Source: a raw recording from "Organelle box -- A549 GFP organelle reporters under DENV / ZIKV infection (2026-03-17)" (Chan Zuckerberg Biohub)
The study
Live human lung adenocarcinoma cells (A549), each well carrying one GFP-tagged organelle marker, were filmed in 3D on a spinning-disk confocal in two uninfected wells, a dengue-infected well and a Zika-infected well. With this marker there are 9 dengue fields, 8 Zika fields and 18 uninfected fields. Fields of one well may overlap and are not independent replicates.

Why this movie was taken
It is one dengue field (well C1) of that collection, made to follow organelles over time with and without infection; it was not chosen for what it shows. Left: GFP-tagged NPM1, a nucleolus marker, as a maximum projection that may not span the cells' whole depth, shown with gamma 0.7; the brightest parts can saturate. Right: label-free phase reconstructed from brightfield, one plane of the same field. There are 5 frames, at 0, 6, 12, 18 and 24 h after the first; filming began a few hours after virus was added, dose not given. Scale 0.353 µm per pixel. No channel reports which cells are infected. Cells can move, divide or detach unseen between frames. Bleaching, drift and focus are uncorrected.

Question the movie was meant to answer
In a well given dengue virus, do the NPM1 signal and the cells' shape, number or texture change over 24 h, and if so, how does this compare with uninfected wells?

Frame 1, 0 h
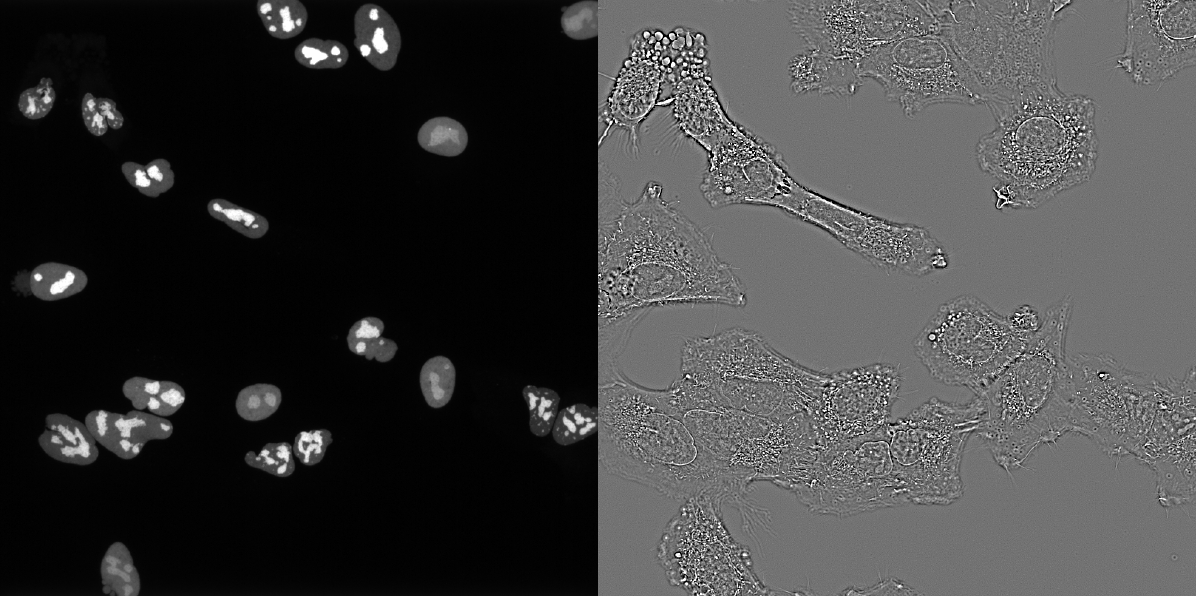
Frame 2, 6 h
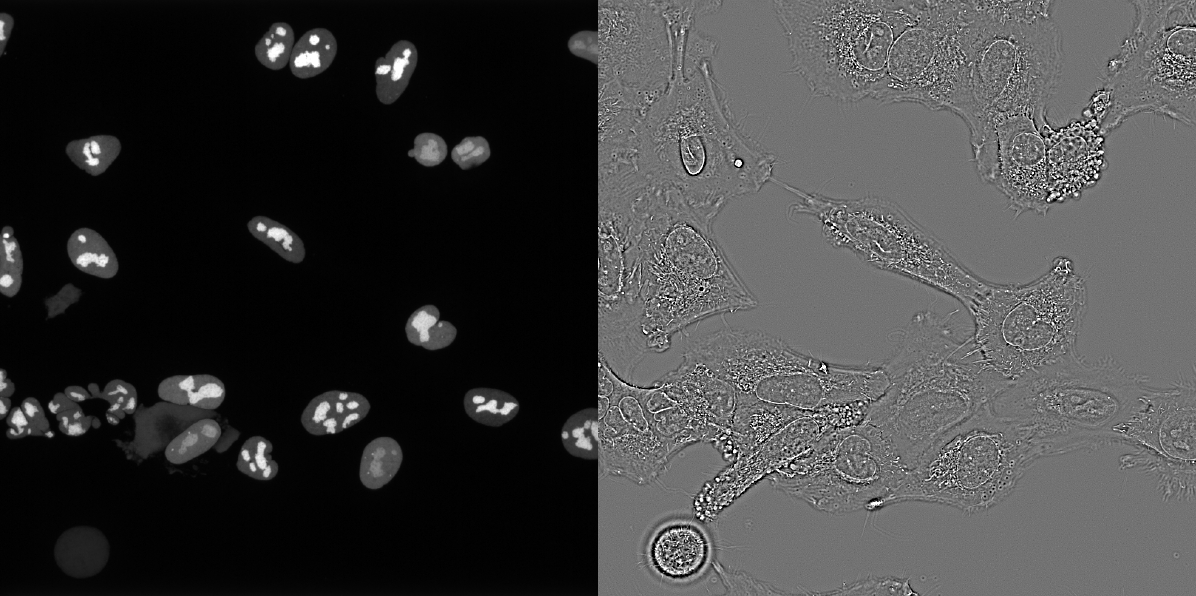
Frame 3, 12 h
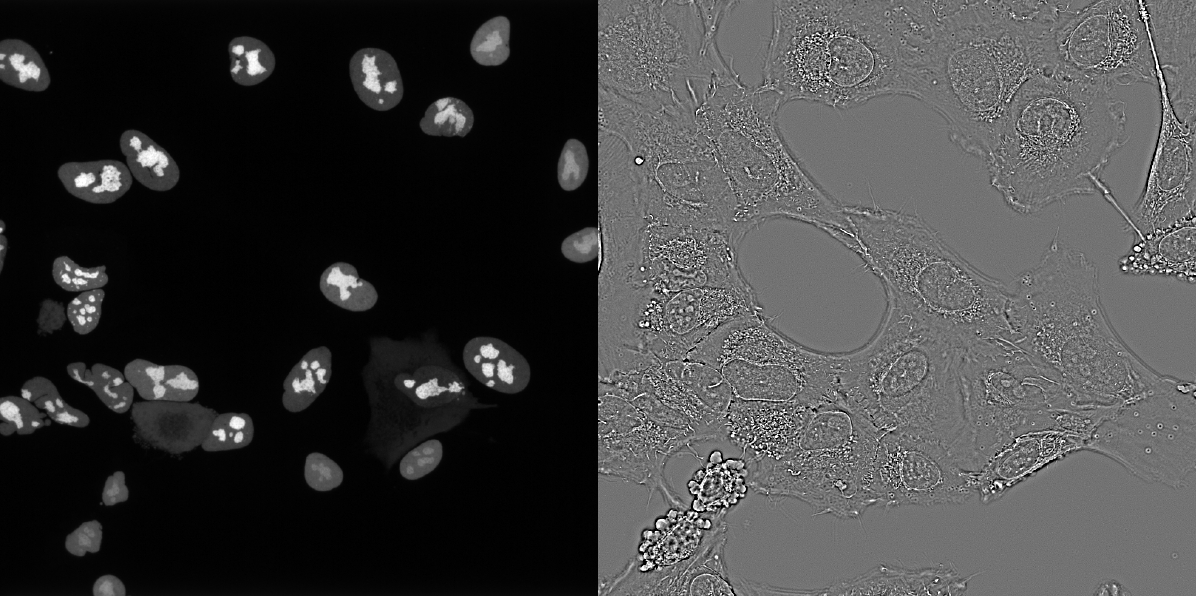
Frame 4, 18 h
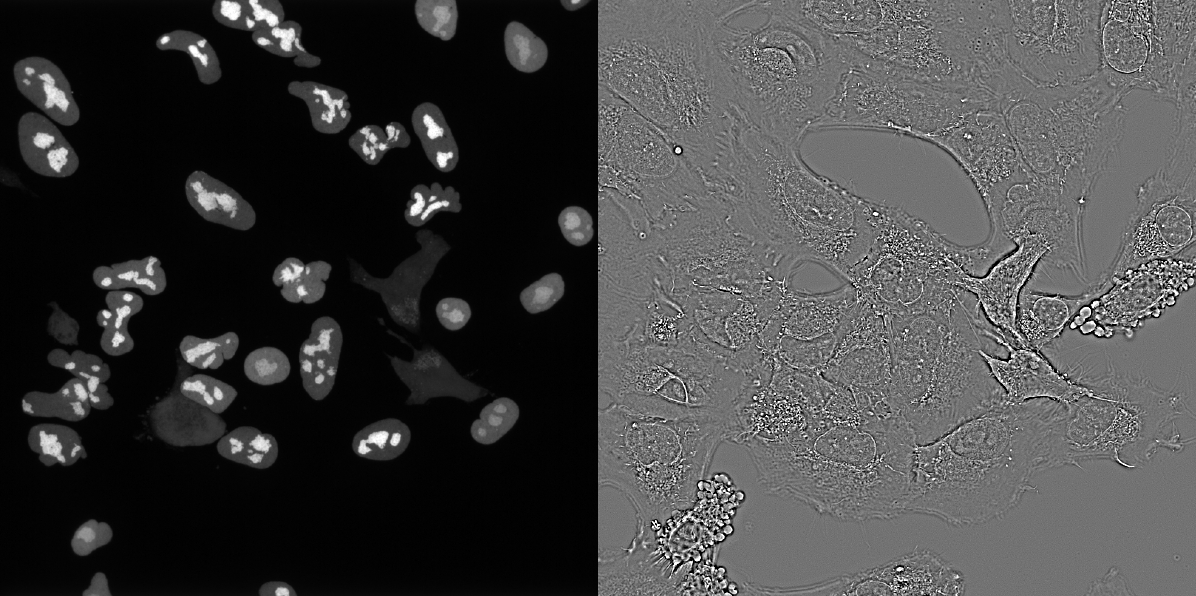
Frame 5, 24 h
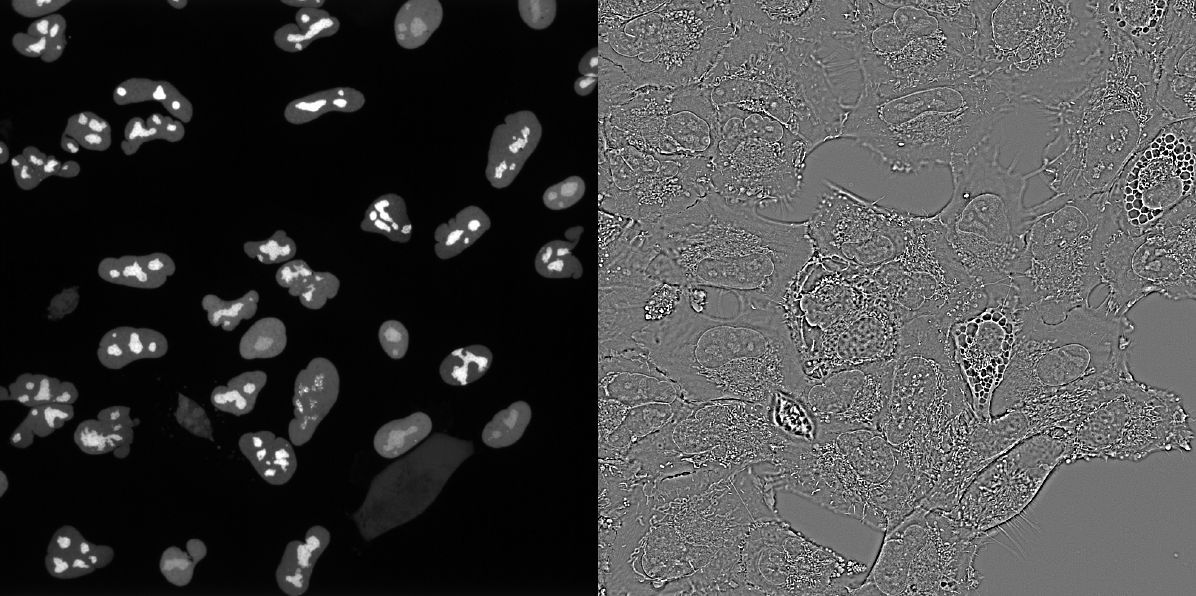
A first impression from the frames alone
A probable cytoplast keeps NPM1 for at least 12 h and may be the anucleate sister of a cell with ring-arranged nuclear lobes. Seen: at 6 h two unusual things appear next to each other. One is an arc of nuclear lobes and micronucleus-like pieces around a clear centre. The other is a cell filled with faint NPM1 that never shows nucleoli or, once uncovered, a nuclear outline. The diffuse cell is still there at 12 and 18 h, changes its margin, probably sends a process between nuclei at 18 h, and is probably a shrunken remnant at 24 h. At 12 h the neighbouring lobes look like elongated, folded nuclei with sharp nucleoli. Known: NPM1 disperses through the cell in mitosis and is re-imported afterwards, and division from a monopolar or badly positioned spindle can leave one daughter without chromatin. Inference: one faulty division could explain both oddities. All the chromatin, arranged around one pole, went to one daughter, and the other inherited mitotic NPM1 it could not import. The notes treat the ring-like nuclei and the diffuse cell separately.

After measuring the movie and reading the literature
Nucleus-free cell beside two lobed nuclei
In a dengue-exposed well, one small spread body with no visible nucleus held a nucleolar protein throughout its cytoplasm in three frames spanning 12 hours; a similar body cut by the image edge appears in an uninfected well, and whether a faulty division made either one is untested.

The tests that would settle this, a z-stack search for a hidden nucleus and a filmed division with a chromatin marker, cannot be run on these movies. No division was seen in any of six movies.

A cell normally keeps NPM1 in its nucleus and nucleoli, releases it during division and re-imports it afterwards. One body in this dengue-exposed field breaks that pattern. It is absent at 0 h and present in 3 of 5 frames, at 6, 12 and 18 h, with diffuse NPM1-GFP of similar grey level (43, 47, 44). It has no nucleolus-like focus, and phase shows no nuclear rim where neighbours have one. Its dim centre is its most granular part in phase (rho -0.74, -0.87, -0.72), as expected for gathered organelles. I judge it a probable cytoplast. At 24 h a smaller phase-bright body nearby may be its remnant.

The maximum projection could not create the body, which is also visible in phase, but it may not span the cell and could miss a nucleus. Gamma, maximum projection and overlap also make summed signal unreliable. With five frames 6 h apart, identity and origin are inferred.

The neighbouring 'ring' is two lobed masses at 6 h, best matched to two folded nuclei at 12 h. One pole collecting all chromatin predicts one nucleus, so that version is weakened. The signal sums do not establish a shared mother: one candidate (822) matches the nuclei plus the body (779), but another (563) matches the nuclei without the body (557), and nucleoplasm brightness favours the second.

Other measurements also count against a firm reading. Visible summed signal varied (223, 314, 268). Mitotic-looking cells elsewhere also have GFP-poor centres, and several have negative texture correlations. The main contrasts are that this body is smaller, shows no plate and appears over 12 h. Death or a piece pinched off after nuclear rupture remains possible.

A dengue effect is not supported. One of five other movies, uninfected UN2_6, has a similar body at 18 and 24 h beside lobed nuclei, but cut by the image edge. Lobed nuclei occur in uninfected wells too.

The record says nothing of this. The nearest paper opened describes artificial cytoplasts; others describe mitotic nucleolar proteins and toroidal nuclei. What may be new is the 12 h of diffuse NPM1 in one untreated case. The last two searches were refused, so novelty is not claimed.

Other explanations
1. Nucleus present but unseen, outside the projection or under a bright neighbour (about 15%). For: a bright nucleus overlaps the body at 6 h and adjoins it later; the dim centre resembles a nuclear position. Against: largely uncovered at 12 h without rim or nucleolus; the dim centre is granular.
2. Flat cell held in mitosis (about 12%). For: flat diffuse cells with plate-like bars occur (UN2_7 24 h, ZIKV_6 6 h); other diffuse cells have GFP-poor centres as deep (DENV_7 0.49, main 24 h 0.63) and some negative texture correlations (-0.33 to -0.56). Against: no plate, three frames 6 h apart, smaller visible area (390-483 against 620-1,050 µm²).
3. Dying or leaking cell, or a piece pinched from a cell whose nucleus ruptured (about 20%). For: marginal specks, shrunken body at 24 h, dim centre filling in over time. Against: spread and similar grey for 12 h.
4. Unrelated neighbours, or not decidable: about 70% for the pairing. Lobed nuclei occur in uninfected wells.
5. Dengue effect: not supported; no infection marker, and an uninfected well has a similar body.

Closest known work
Nearest opened: PMC7500557 (passages): drug-and-spin cytoplasts re-seeded and measured 3-5 h later. Same: anucleate spread cells. Differs: made artificially, no NPM1. Left as possibly new: diffuse NPM1 kept for 12 h in a body that formed without such treatment, in one case.
PMC4032110 (passages): NPM1/B23 and other nucleolar proteins join the mitotic chromosome periphery; without Ki-67 some stay in cytoplasmic aggregates during mitotic exit until nuclei reform. Same: nucleolar protein in the cytoplasm around mitosis. Differs: nuclei present, aggregates.
PMC10822581 (passages): toroidal nuclei as a chromosomal-instability marker. Same: clear centre. Differs: here two nuclei; no anucleate sister in the passages read.
PMC6721694 (passages): heat-induced multipolar divisions; the word search returned no anucleate daughter.
PMC12341899 (not opened, abstract opening only): locomotion of enucleated cells.

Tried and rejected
Monopolar 'one ring nucleus' version: weakened by two nuclei at 12 h. Signal balance as evidence of parentage: rejected, since it fits two candidate mothers, one of them without the body. Phase-texture correlation as a sole test: rejected, since mitotic-looking cells are also often negative. Automatic list of diffuse bodies: used only as a finder, because it includes halos and thin parts of nuclei. Dengue specificity: unsupported. Counting single-frame diffuse cells as cytoplasts: rejected.

